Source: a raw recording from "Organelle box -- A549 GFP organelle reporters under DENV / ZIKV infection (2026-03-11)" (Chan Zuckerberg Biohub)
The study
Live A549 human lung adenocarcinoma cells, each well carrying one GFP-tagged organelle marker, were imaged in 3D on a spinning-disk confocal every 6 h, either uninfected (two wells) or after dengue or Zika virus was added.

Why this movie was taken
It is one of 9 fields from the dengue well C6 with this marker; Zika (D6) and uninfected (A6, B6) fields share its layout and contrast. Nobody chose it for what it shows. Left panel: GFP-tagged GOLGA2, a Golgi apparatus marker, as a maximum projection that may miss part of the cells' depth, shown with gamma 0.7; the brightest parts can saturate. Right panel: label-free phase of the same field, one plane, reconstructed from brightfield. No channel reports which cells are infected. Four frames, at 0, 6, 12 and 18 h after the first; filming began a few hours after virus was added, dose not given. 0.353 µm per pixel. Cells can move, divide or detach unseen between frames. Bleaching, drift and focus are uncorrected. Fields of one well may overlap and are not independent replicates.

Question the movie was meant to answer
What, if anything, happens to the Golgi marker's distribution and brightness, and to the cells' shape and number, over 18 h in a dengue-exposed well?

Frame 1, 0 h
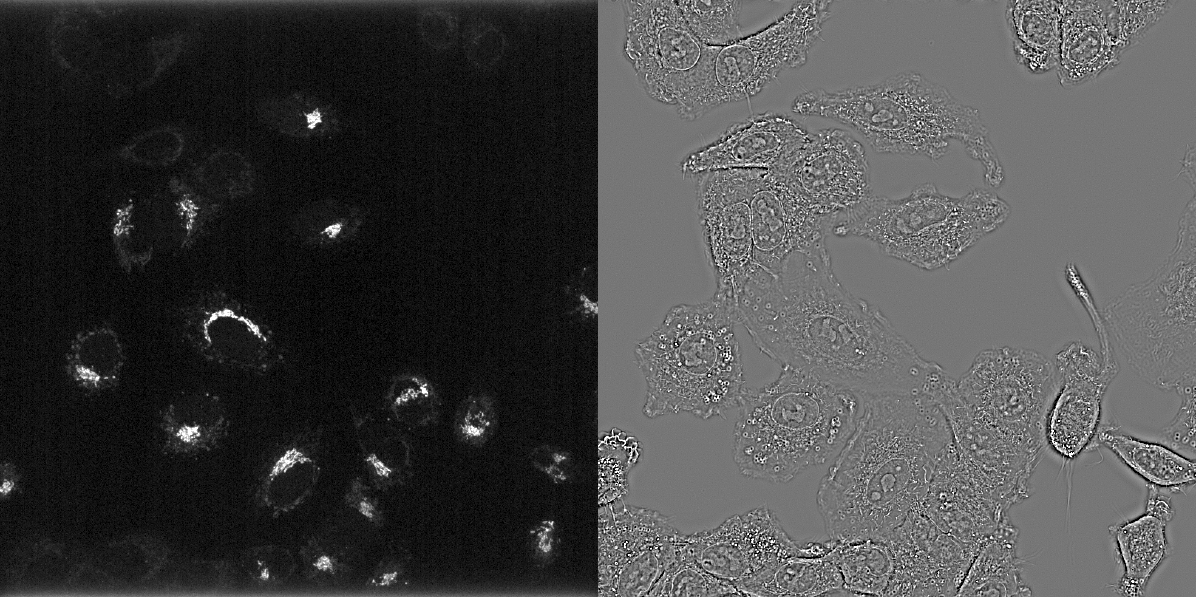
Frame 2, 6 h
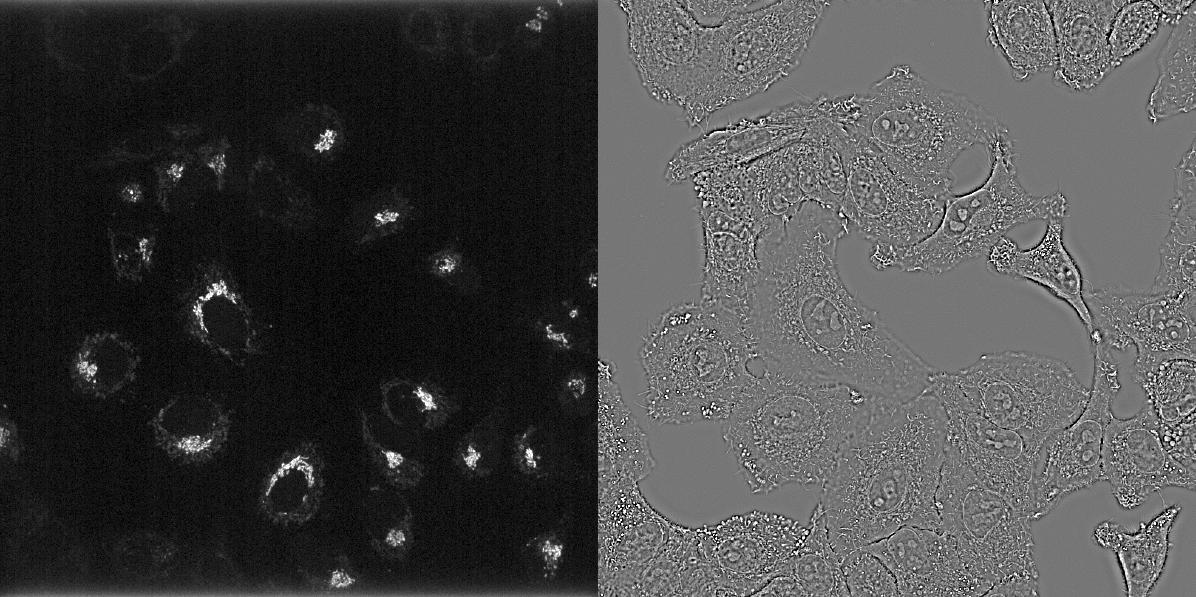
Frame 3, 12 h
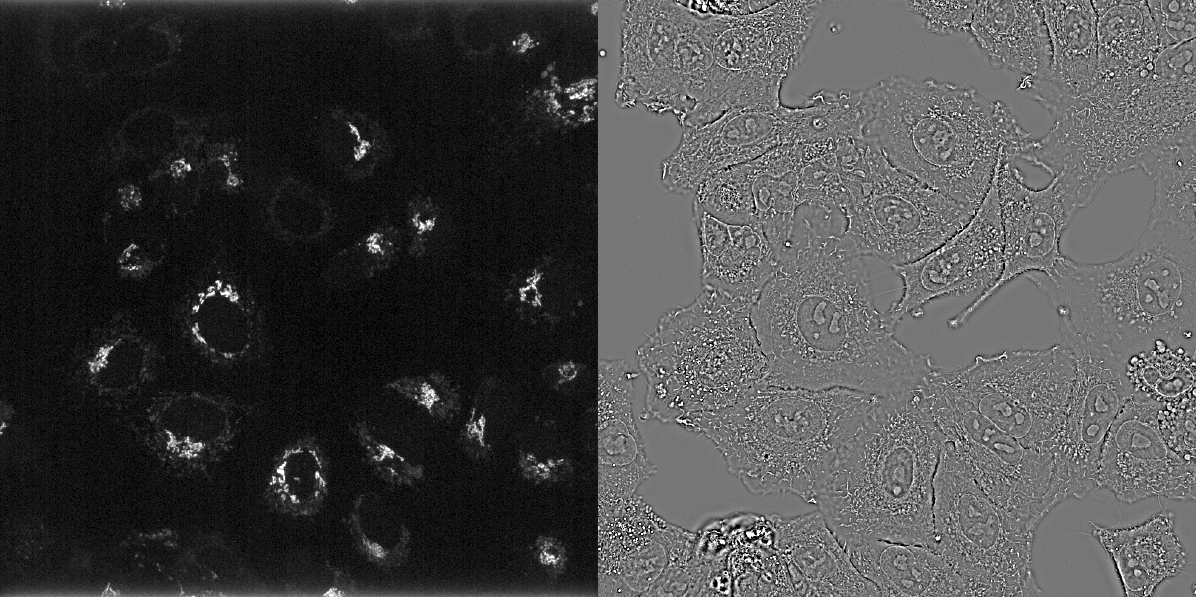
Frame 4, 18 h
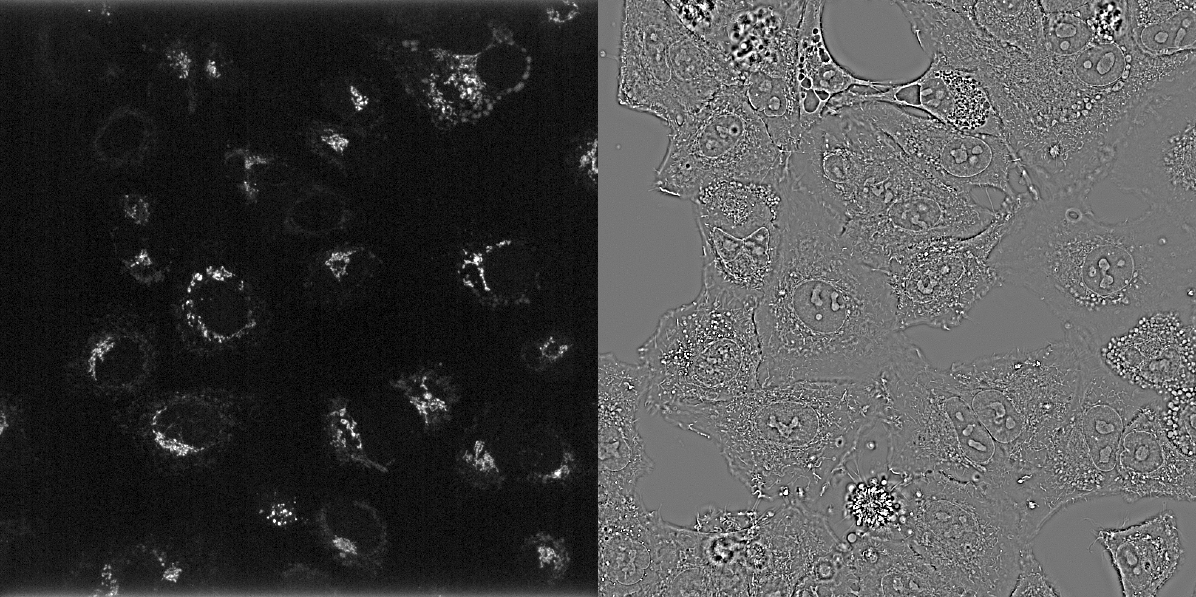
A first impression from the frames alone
Dim round GM130 bodies coincide with phase vesicles beside a widely dispersed Golgi. At 18 h this cell has many bright scattered Golgi elements plus dimmer, smoother round bodies lining the nucleus that match vesicles in phase. A cis-Golgi matrix protein is not expected on large phase-visible vesicles. Lysosomes receiving Golgi or reporter by autophagy, swollen Golgi or intermediate-compartment membrane, or autofluorescent bodies could explain them. No other cell in the field shows them as clearly.

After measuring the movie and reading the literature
Round glowing bodies beside a scattered Golgi
In one dengue-well cell, dim round spots in the Golgi-reporter channel truly coincide with round vesicles seen without any label, but similar weaker rows also turn up in a second dengue field and in an uninfected cell, so nothing ties them to the virus.

What cannot be tested comes first: there is no lysosome, autophagy or infection marker, no empty channel and no z-stack, so what these bodies are, and why they appear, is open.

What is seen is sound. At 18 h a broad cell with a scattered Golgi has a row of dim, smooth, round GFP bodies beside its nucleus, lying on round label-free vesicles. Ten of 14 vesicles in the row are labelled, or 12 of 29 if every phase body around the nucleus is counted. No displacement of 3 pixels or more, out of 600, gives as strong a match; some 1-2 pixel shifts do, as body size predicts. Among 429 groups of phase bodies in six movies this one has the highest labelled share (10 of 15), though only the fifth-highest z, and 62 groups exceed z 3. So weak coincidence is common and this cell is an extreme of it.

Further checking changed the verdict on uniqueness. A second dengue field has a similar but fainter row beside a spread Golgi (12 of 40 labelled; 1 of 580 shifts as high), not significant in the same area at 12 h. An uninfected field has a row of dim round bodies near a nucleus at 0 h, with a partial phase match (3 of 12; z 4.0). Dengue is therefore not needed for this kind of appearance, and three cells cannot show a difference in frequency.

Lysosome-type bodies holding reporter or GFP remnant remain the best account (about 40%, inferred): the bodies are filled, dense and dimmer than the Golgi, and Golgi fragments are known to reach lysosomes. Against it, GFP dims in acid and those studies blocked acidification. Autofluorescent bodies are almost as likely (33%). The dark vesicles of a neighbour (1 of 28 labelled) argue against a general glow, but they differ in phase contrast and that cell's Golgi is dimmer. Swollen Golgi membrane (13%), debris (6%; dying cells abut both dengue examples) and condensates (5%; published ones are mainly nuclear) are less likely.

Could the processing produce it? The maximum projection could place GFP over vesicles at another depth, and blur could fill a rim. The ordered body-by-body match makes pure projection overlap unlikely but does not exclude it. Display gamma was inverted before measuring; saturation is not involved; no frames were averaged by me.

The nearest paper opened is PMC11250848. What remains new is only the large, phase-visible form in untreated A549 cells, of unknown identity. The dataset has no paper.

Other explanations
1. Autofluorescent residual bodies, not reporter: 33%. For: filled, dim, present in an uninfected cell apart from bright Golgi; dim haze matching worm-like phase structures in another cell suggests some non-Golgi signal in this channel. Against: a vesicle-packed neighbour is dark (1 of 28 labelled). That control is weak: its vesicles have lower phase contrast (36 against 47) and its Golgi is dimmer (0.41 against 0.65), and they may lie outside the projected depth.
2. Swollen Golgi or ER-Golgi intermediate membrane: 13%. For: the row continues from the scattered Golgi. Against: filled, dimmer than Golgi, dense in phase; a blurred projection could hide a rim.
3. Golgin condensates from overexpression: 5%. Round and filled, but published GM130 droplets are mainly nuclear and this nucleus is empty.
4. Debris from dying cells, taken up or lying on the cell: 6%. For: a dying cell abuts both dengue examples. Against: ordered perinuclear row, some bodies present at 12 h.
5. Overlap in projection, or chance: 3%. Chance is excluded in x and y for the main cell by the shift test; depth is not tested.

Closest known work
Nearest opened: PMC11250848 (passages read): GM130-positive Golgi fragments in autophagosomes and lysosomes of starved MEFs with bafilomycin. Same: a Golgi marker on cytoplasmic bodies. Differs: small puncta, starvation and drug, organelle markers used, no label-free match, no virus. Left as new: only the untreated A549 appearance of about 2 µm phase-visible bodies, identity unknown.
PMC10620096 (passages opened): YIPF3/YIPF4 Golgiphagy receptors; mNEON-YIPF4 puncta reach LAMP1 compartments on starvation with bafilomycin.
PMC7160038 and PMC7589415 (passages opened): overexpressed GM130 forms round droplets, mainly nuclear; differs in place and brightness.
PMC6972958 (abstract opening only): proteasomal degradation of GM130 with Golgi dispersal.
PMC7564011 (abstract opening only): flavivirus egress in autophagosome-derived organelles; GM130 not mentioned in the part seen.

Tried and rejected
My first report said 0 of 5 repeats; an unselected scan and viewing found two lookalikes, so that was withdrawn. I also withdrew 'equally contrasted' for the neighbour's vesicles after measuring them. A first phase threshold was too strict and was lowered to one that recovers the visible vesicles. The strict cluster test gives 11 matched bodies here and at most 5 in any other movie; at a looser setting it is 11 against 8, at a stricter one 9 against 3, and it misses both lookalikes. Whole-field shares of labelled phase bodies do not separate dengue from uninfected. Of four tests on two bright uninfected cells three were null and one had z 3.3 from small puncta.

